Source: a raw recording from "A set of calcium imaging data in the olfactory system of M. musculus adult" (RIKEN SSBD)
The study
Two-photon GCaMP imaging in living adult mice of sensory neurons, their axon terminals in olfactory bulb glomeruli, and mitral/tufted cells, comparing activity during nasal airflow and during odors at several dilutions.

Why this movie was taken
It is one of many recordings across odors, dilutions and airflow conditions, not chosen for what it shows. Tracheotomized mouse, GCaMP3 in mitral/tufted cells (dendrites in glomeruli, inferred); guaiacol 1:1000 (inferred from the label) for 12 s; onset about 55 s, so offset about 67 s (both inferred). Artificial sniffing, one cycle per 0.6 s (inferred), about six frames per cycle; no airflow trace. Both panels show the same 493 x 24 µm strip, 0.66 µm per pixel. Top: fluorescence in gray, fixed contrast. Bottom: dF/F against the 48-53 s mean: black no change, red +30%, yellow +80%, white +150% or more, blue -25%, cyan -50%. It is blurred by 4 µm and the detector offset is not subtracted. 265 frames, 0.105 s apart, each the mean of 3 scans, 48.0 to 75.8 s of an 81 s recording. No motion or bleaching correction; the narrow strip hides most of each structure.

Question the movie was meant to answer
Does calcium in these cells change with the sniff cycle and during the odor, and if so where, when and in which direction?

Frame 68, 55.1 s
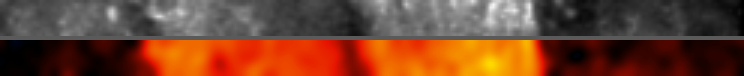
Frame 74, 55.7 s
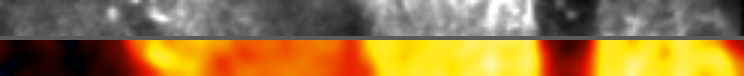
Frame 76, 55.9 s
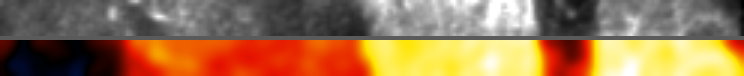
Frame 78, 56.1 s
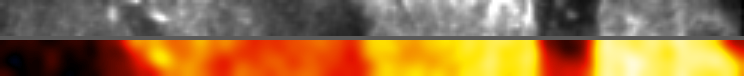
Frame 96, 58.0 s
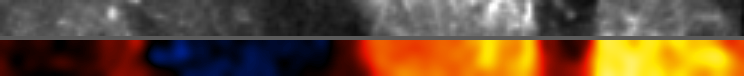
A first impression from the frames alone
Brief odor excitation, then loss of both odor and airflow responses that outlasts the odor by about 6.5 s. Seen: calcium jumps to 40-50% at 55.1 s, peaks near 70%, returns to the mean by 57.4 s, then stays 15-22% below it with no sniff peak until about 73.7 s. The second glomerulus keeps its rhythm and the third stays high during odor, so odor loss, bleaching or a stopped airflow cannot explain it. The summary reports the same sequence in three other trials. Inference: strongly driven sensory neurons may adapt or enter spike failure, so mechanical drive fails together with odor drive. Prolonged inhibition of the tuft or of transmitter release from sensory axons is the main alternative. If the input fails, a highly sensitive glomerulus would report odor onset and then fall silent, even to airflow.

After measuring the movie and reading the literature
One glomerulus falls silent after an odor
In all four recordings of the same patch of output-cell dendrites in one mouse olfactory bulb, guaiacol evokes a strong response that fades within about 2.5 seconds to below resting level, after which the patch ignores even plain airflow until about 5 to 7 seconds after the odor ends, while a neighboring patch keeps following each sniff; the cause was not tested.

The cause of this silence could not be tested: the files hold no sensory axons, glutamate, drug block, dilution series or odor-free trial. What can be shown is what the output-cell dendrites do, in 4 of 4 trials of one domain, B, in one field.

Before guaiacol, B follows every artificial sniff with a rhythm as large as its neighbor C's (11.7 and 11.4%). The odor then changes it in three steps. It jumps to about +68%; the next peaks are 47, 24 and 7%, and it passes below its pre-odor mean about 2.5 s after onset. While odor continues it sinks to 14-18% below the mean, lower than its old sniff troughs (-12%), keeping only a tenth of its rhythm, shifted by nearly half a cycle. The first reader missed that remnant. At odor offset, inferred from the collapse of E, the remnant goes and B lies on a flat floor near -20%. Only 2 of 56 blocks of B then exceed three times noise at the sniff frequency, against 56 of 56 before, while C shows 15-18%. Sniff peaks return at 72.4-74.2 s, about 5-7 s after odor, and are still growing at the end.

Motion, saturation and bleaching do not explain it. Averaging three scans and blurring could hide fast or steady firing, but not a sniff rhythm that they leave intact in C.

The reading I favor, at about 55%, is that the sensory neurons feeding B adapt or stop spiking, so odor and airflow drive fail together. Sniff-by-sniff fading, gradual recovery, and neighbors that brighten after offset in all four trials fit this. So do published links between calcium suppression and lost glutamate. Inhibition confined to the glomerulus, about 28%, gives the same flat floor and is favored in other work on high-affinity glomeruli. Several results do not help my reading: some shifted rhythm survives during odor; silence length does not follow the initial peak; and C and E respond more in dF/F without falling silent. B's supposed high sensitivity is not shown.

The nearest opened paper, PMC8059884, reports adapting and suppressive glomerular input over repeated sniffs. PMC13066794 reports seconds of suppression after odor in responding glomeruli. What remains possibly new is that airflow responses are lost with odor responses, and stay lost after odor, in one glomerulus. The probable source paper was not readable and may plot these very trials. Imaging axons and output cells together across dilutions would decide.

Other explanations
(1) Intraglomerular inhibition (GABA-A on the tuft, or GABA-B/dopamine suppression of sensory release), about 28%. For: flat floor; high-affinity glomeruli with falling responses are explained by inhibition, not adaptation, in PMC11908152 [28]; PMC13066794 argues that sensory adaptation alone cannot explain post-odor dynamics [22]. Against: it must last 5-7 s past the odor and remove about 96% or more of the rhythm in B while A and C rise.
(2) Intrinsic silencing of mitral/tufted cells, about 8%. Against: airflow-evoked synaptic calcium in the tuft would have to vanish too.
(3) Lateral inhibition from C or E, about 4%. Against: B is at its floor after E has largely collapsed; C is still active, so C is not excluded.
(4) Guaiacol lingering in mucus as an antagonist, about 4% as sole cause, since B is first strongly excited; it could still prolong adaptation.
(5) Artefact, about 1%: motion, bleaching, saturation, stopped airflow and phase cancellation fail the tests in 8, 19 and 34.
The small odor-period rhythm is unexplained: spill-over from A or C is unlikely because theirs persists after offset [14]; its phase is about -94 to -117 degrees from E [34], so simple spill-over from E is unlikely too. Out-of-focus odor-driven fibers remain possible.

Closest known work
Nearest opened: PMC8059884 (passages). Mouse glomerular glutamate and mitral/tufted calcium; repeated inhalations give adapting and suppressive responses, adapting more at higher concentration. Same: sniff-by-sniff adaptation and falls below baseline. Differs: odor 2-8 s; the passages read do not report airflow responses lost for seconds after odor. That is what is left as possibly new.
PMC13066794 (passages): mouse mitral/tufted glomeruli; glomeruli active in odor are suppressed after offset for seconds while others rebound. Same: post-odor suppression with neighbors rising. Differs: passages read do not separate sniff-locked activity; here silence begins during odor.
PMC4585128 (passages): 30 s odor weakens later odor responses for minutes, mainly peripherally. Differs: partial loss (about 70% left), odor tests rather than airflow.
PMC6666444 (Lecoq 2009; not in the open collection; known through): fast peripheral adaptation at high concentration in rat.
PMC6045664 (passages): depolarization-induced sodium-channel inactivation limits sensory-neuron spiking; a mechanism only.
PMC11908152 (passages): supports the inhibition rival. PMC4672005 (passages): adaptation over sniffs. PMC13116878 (passages): airflow drives basal glomerular activity. PMC8369031 (passages): review of adaptation.

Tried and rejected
Bleaching, drift, saturation, repeated frames: rejected. Stopped airflow: rejected, C keeps its rhythm. Rhythm hidden by out-of-phase parts of B: rejected, 54 of 56 blocks at noise. Two glomeruli inside B: no evidence, B1 and B2 agree. Spill-over of A, C or E as the odor-period remnant: unlikely by persistence or phase. Silence length against initial peak: no relation, n = 4 and narrow range. Later recovery in later trials (72.5, 72.4, 73.8, 74.2 s): n = 4, no claim. Processing: each frame averages three scans over 0.105 s and the display blurs 4 µm; this weakens a 1.67 Hz rhythm only slightly and acts alike on C and on B before odor, so it cannot make the silence. It would hide steady or fast firing and single dendrites, so 'silent' means no sniff-locked calcium above noise. The excerpt ends before full recovery. dF/F was decoded from colors, and agrees with gray (r = 0.9999 in the four trials), though both come from the same recording. One paper id recalled from memory was unrelated, another not open.

